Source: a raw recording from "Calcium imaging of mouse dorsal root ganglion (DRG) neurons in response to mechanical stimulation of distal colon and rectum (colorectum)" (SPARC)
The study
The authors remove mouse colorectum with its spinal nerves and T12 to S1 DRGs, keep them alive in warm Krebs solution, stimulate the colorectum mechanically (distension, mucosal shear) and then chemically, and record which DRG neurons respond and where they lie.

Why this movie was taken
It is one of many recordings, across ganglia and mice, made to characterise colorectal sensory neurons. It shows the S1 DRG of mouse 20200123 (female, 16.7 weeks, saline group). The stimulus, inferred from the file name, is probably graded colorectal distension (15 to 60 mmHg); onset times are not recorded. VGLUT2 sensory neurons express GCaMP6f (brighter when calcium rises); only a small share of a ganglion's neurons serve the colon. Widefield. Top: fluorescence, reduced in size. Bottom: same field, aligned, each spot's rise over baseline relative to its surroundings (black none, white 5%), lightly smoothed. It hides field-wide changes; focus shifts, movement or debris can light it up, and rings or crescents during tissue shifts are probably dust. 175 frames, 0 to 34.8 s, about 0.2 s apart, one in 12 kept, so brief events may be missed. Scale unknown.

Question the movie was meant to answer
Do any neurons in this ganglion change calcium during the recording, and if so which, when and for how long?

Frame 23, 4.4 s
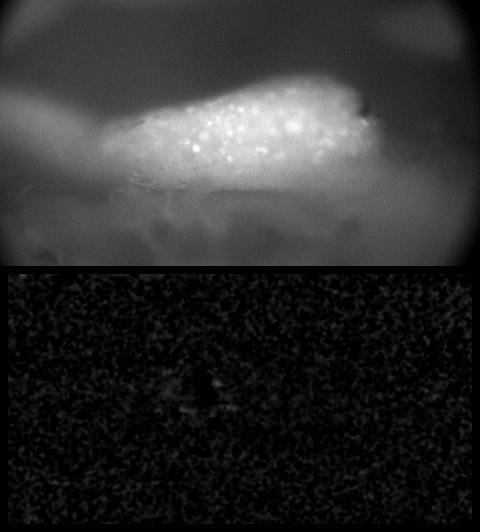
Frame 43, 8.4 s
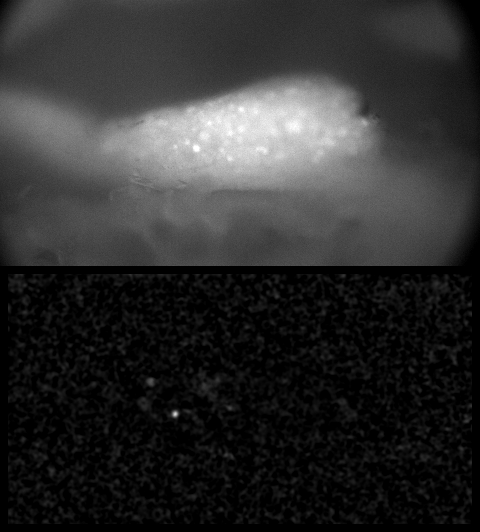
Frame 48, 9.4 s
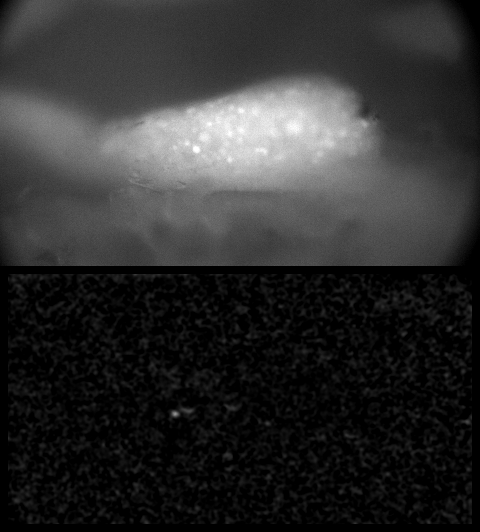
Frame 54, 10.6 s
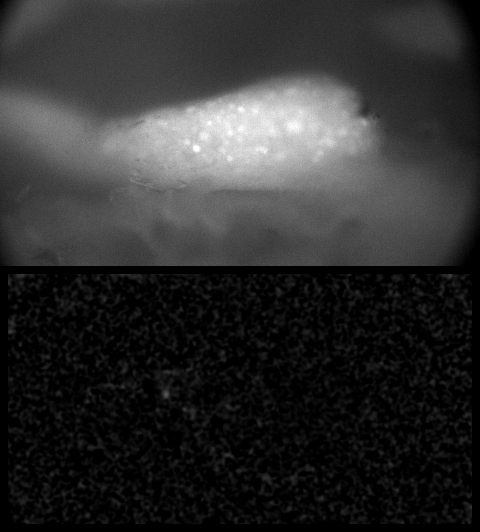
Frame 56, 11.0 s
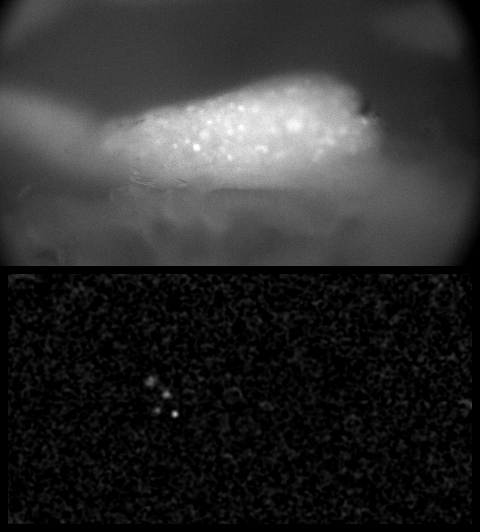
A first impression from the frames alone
A stretch-locked neuron progressively loses its link to the stretch over four holds. Seen: the first bout fits the first hold and ends soon after release. The second starts with the second hold but lasts about 10 s, bridges a rest and ends in mid-hold near 21 s. The third begins near 22.4 s as tension eases, grows after the fourth pull and collapses by 25.6 s in still tissue. Two more bouts follow, the last at rest from 33 s. Inference: repeated stretch may move the cell from following its stimulus into intermittent bursting. Pump-driven hyperpolarisation or sodium channel inactivation could end bouts, and rebound could restart them. Such a change within 30 s would mean a single neuron's response to a step depends on history as well as pressure.

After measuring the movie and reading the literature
One gut-stretch neuron follows first stretch, then drifts
In three of three stretch recordings from one ganglion, a single gut-sensing nerve cell switched on and off with the first stretch but followed only two of the nine later ones cleanly, sometimes staying active through a short rest or fading during a stretch; why is unknown.

What cannot be tested comes first: there is no pressure trace, gut video, spike record or repeat of identical steps, so the cause of this behaviour is unknown and stretch history cannot be separated from rising pressure. What is seen is one small S1 neuron that follows the first stretch cleanly and later stops keeping time.

The calcium signal is real. It is a compact spot far above its 0.4% noise, beside a bright soma that stays within 1.3%. Ganglion displacement supplies the stimulus clock, four roughly 5-s holds that match the published graded steps. The cell switches on and off with hold 1, stays active through the 1.4-s second rest, fades in hold 3, revives around its release, collapses in hold 4 while tissue is still, and is active again at rest from 33 s. Fitted positions show that every bout comes from the same source, and four choices of background give the same cycle pattern.

The same cell repeats the pattern in outline in both other distension recordings; one is filed as shear but carries four stabilisation steps. Its first cycle is locked in 3 of 3 runs and later cycles in 2 of 9 (indicative p=0.045, post hoc). A rest is bridged in 3 of 3 runs. It is near silent before stimulation in 5 of 5 S1 recordings. Neighbour A is locked in 11 of 12 cycles; its one failure is in the blurred run, in the same rest that T bridges. Neighbour C is silent in 12 of 12 rests but strictly locked in only 7 of 12 cycles.

Several results go against a progressive effect of repeated stretch. The cell re-locks in one run, stays locked for two cycles in another, and fires irregularly in one probable shear run with a single step. Mid-hold fading and late bouts each occur in 2 of 3 runs. Circular-shift tests within the main movie do not reach significance in either half. Pump, sodium-channel and rebound mechanisms are speculation.

The main rival is a local contraction, residual pressure or outflow at this cell's own endings. Muscular/mucosal afferents are known to respond to contraction and mucosal distortion, some rises coincide with release, and nifedipine is not in the 2021 bath recipe. Neighbours with other receptive fields cannot exclude it.

The nearest opened papers, PMC6513768 and PMC7991386, classify neurons by which steps excite them; the passages read report no cycle-by-cycle unlocking. What is left as new is a repeatable behaviour of one cell in one mouse.

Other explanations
1. Local contraction, residual pressure or outflow at T's own receptive field (about 35%). FOR: T responds at shear onset in 2 of 2 runs; it rises at some releases (main hold 3; lyr2_2_S hold 2, 2.8% to about 7%); nifedipine is listed in the 2019 bath but not in the 2021 Krebs recipe. AGAINST: A and C mostly show no parallel change, though their endings may lie elsewhere; the release rise is inconsistent (first release only a fall in 3 of 3).
2. Slow or saturated GCaMP (about 7%, bridging only). AGAINST: T falls within about 1.5 s at rest 1; cannot make late bouts.
3. Focus, motion or a second cell's light (about 3%). AGAINST: fitted centre constant across bouts in 3 of 3 runs; stable bright neighbour; four backgrounds agree. Motion linearly explains 29% of T's variance, as any stretch-driven cell would show.
4. Stable randomness, with first-cycle locking favoured because every run starts from silence (about 5% as a separate account). It fits re-locking and is hard to separate from the preferred description.

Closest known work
Nearest: PMC6513768 (opened in passages), same group, sensor, steps and S1 ganglia. Same: neurons responding to graded distension. Differs: classifies response type and soma position, no cycle-by-cycle history in the passages read. Left as new: one S1 cell that locks to the first step and then unlocks irregularly. That paper says muscular-mucosal afferents are absent from S1; T's response at shear onset might conflict, but a small displacement there leaves pressure as an explanation.
PMC7991386 (opened): method and classification, as above.
PMC3791392 (opened in passages): ongoing calcium discharge in rectal endings under maintained stretch; no step-and-release irregularity in the passages read.
PMC11017743 (opened in passages): spontaneous calcium transients in DRG neurons in an inflammatory model; not stretch-triggered.
PMC6288476 (opened in passages): pelvic muscular/mucosal afferents respond to distension or contraction and mucosal distortion, which supports rival 1.
After-discharge and irregular adaptation are familiar kinds from general knowledge, not tested by a source here.

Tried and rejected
Phase-correlation registration partly locked to fixed pattern in some files; redone by least squares, T unchanged (a check failed on a library argument). Backgrounds 5-8, 8-13, 14-20 px and whole-field: same T cycle result, except the size of lyr0_2 hold 4. Second overlapping cell: rejected by constant fitted centres. Simultaneous two-camera recording of the three distension runs: rejected, cell E does not match. Uniform release response and smooth progression: rejected. A first Fisher table in a check used a miscounted row (p=0.18); the table matching the a check counts gives p=0.045. The 'shear' label of lyr2_2_S: rejected from its stepped borders; that -S means stabilised is an inference.
Could the data handling have made it? The raw panel is reduced in size and keeps one frame in 12 without my averaging; 0.2-s sampling can hide brief events but is unlikely to create bouts lasting seconds. The smoothed difference panel was not relied on. lyr2_2_S was apparently stabilised before deposit. Widefield light mixes depths, but the source position is constant.

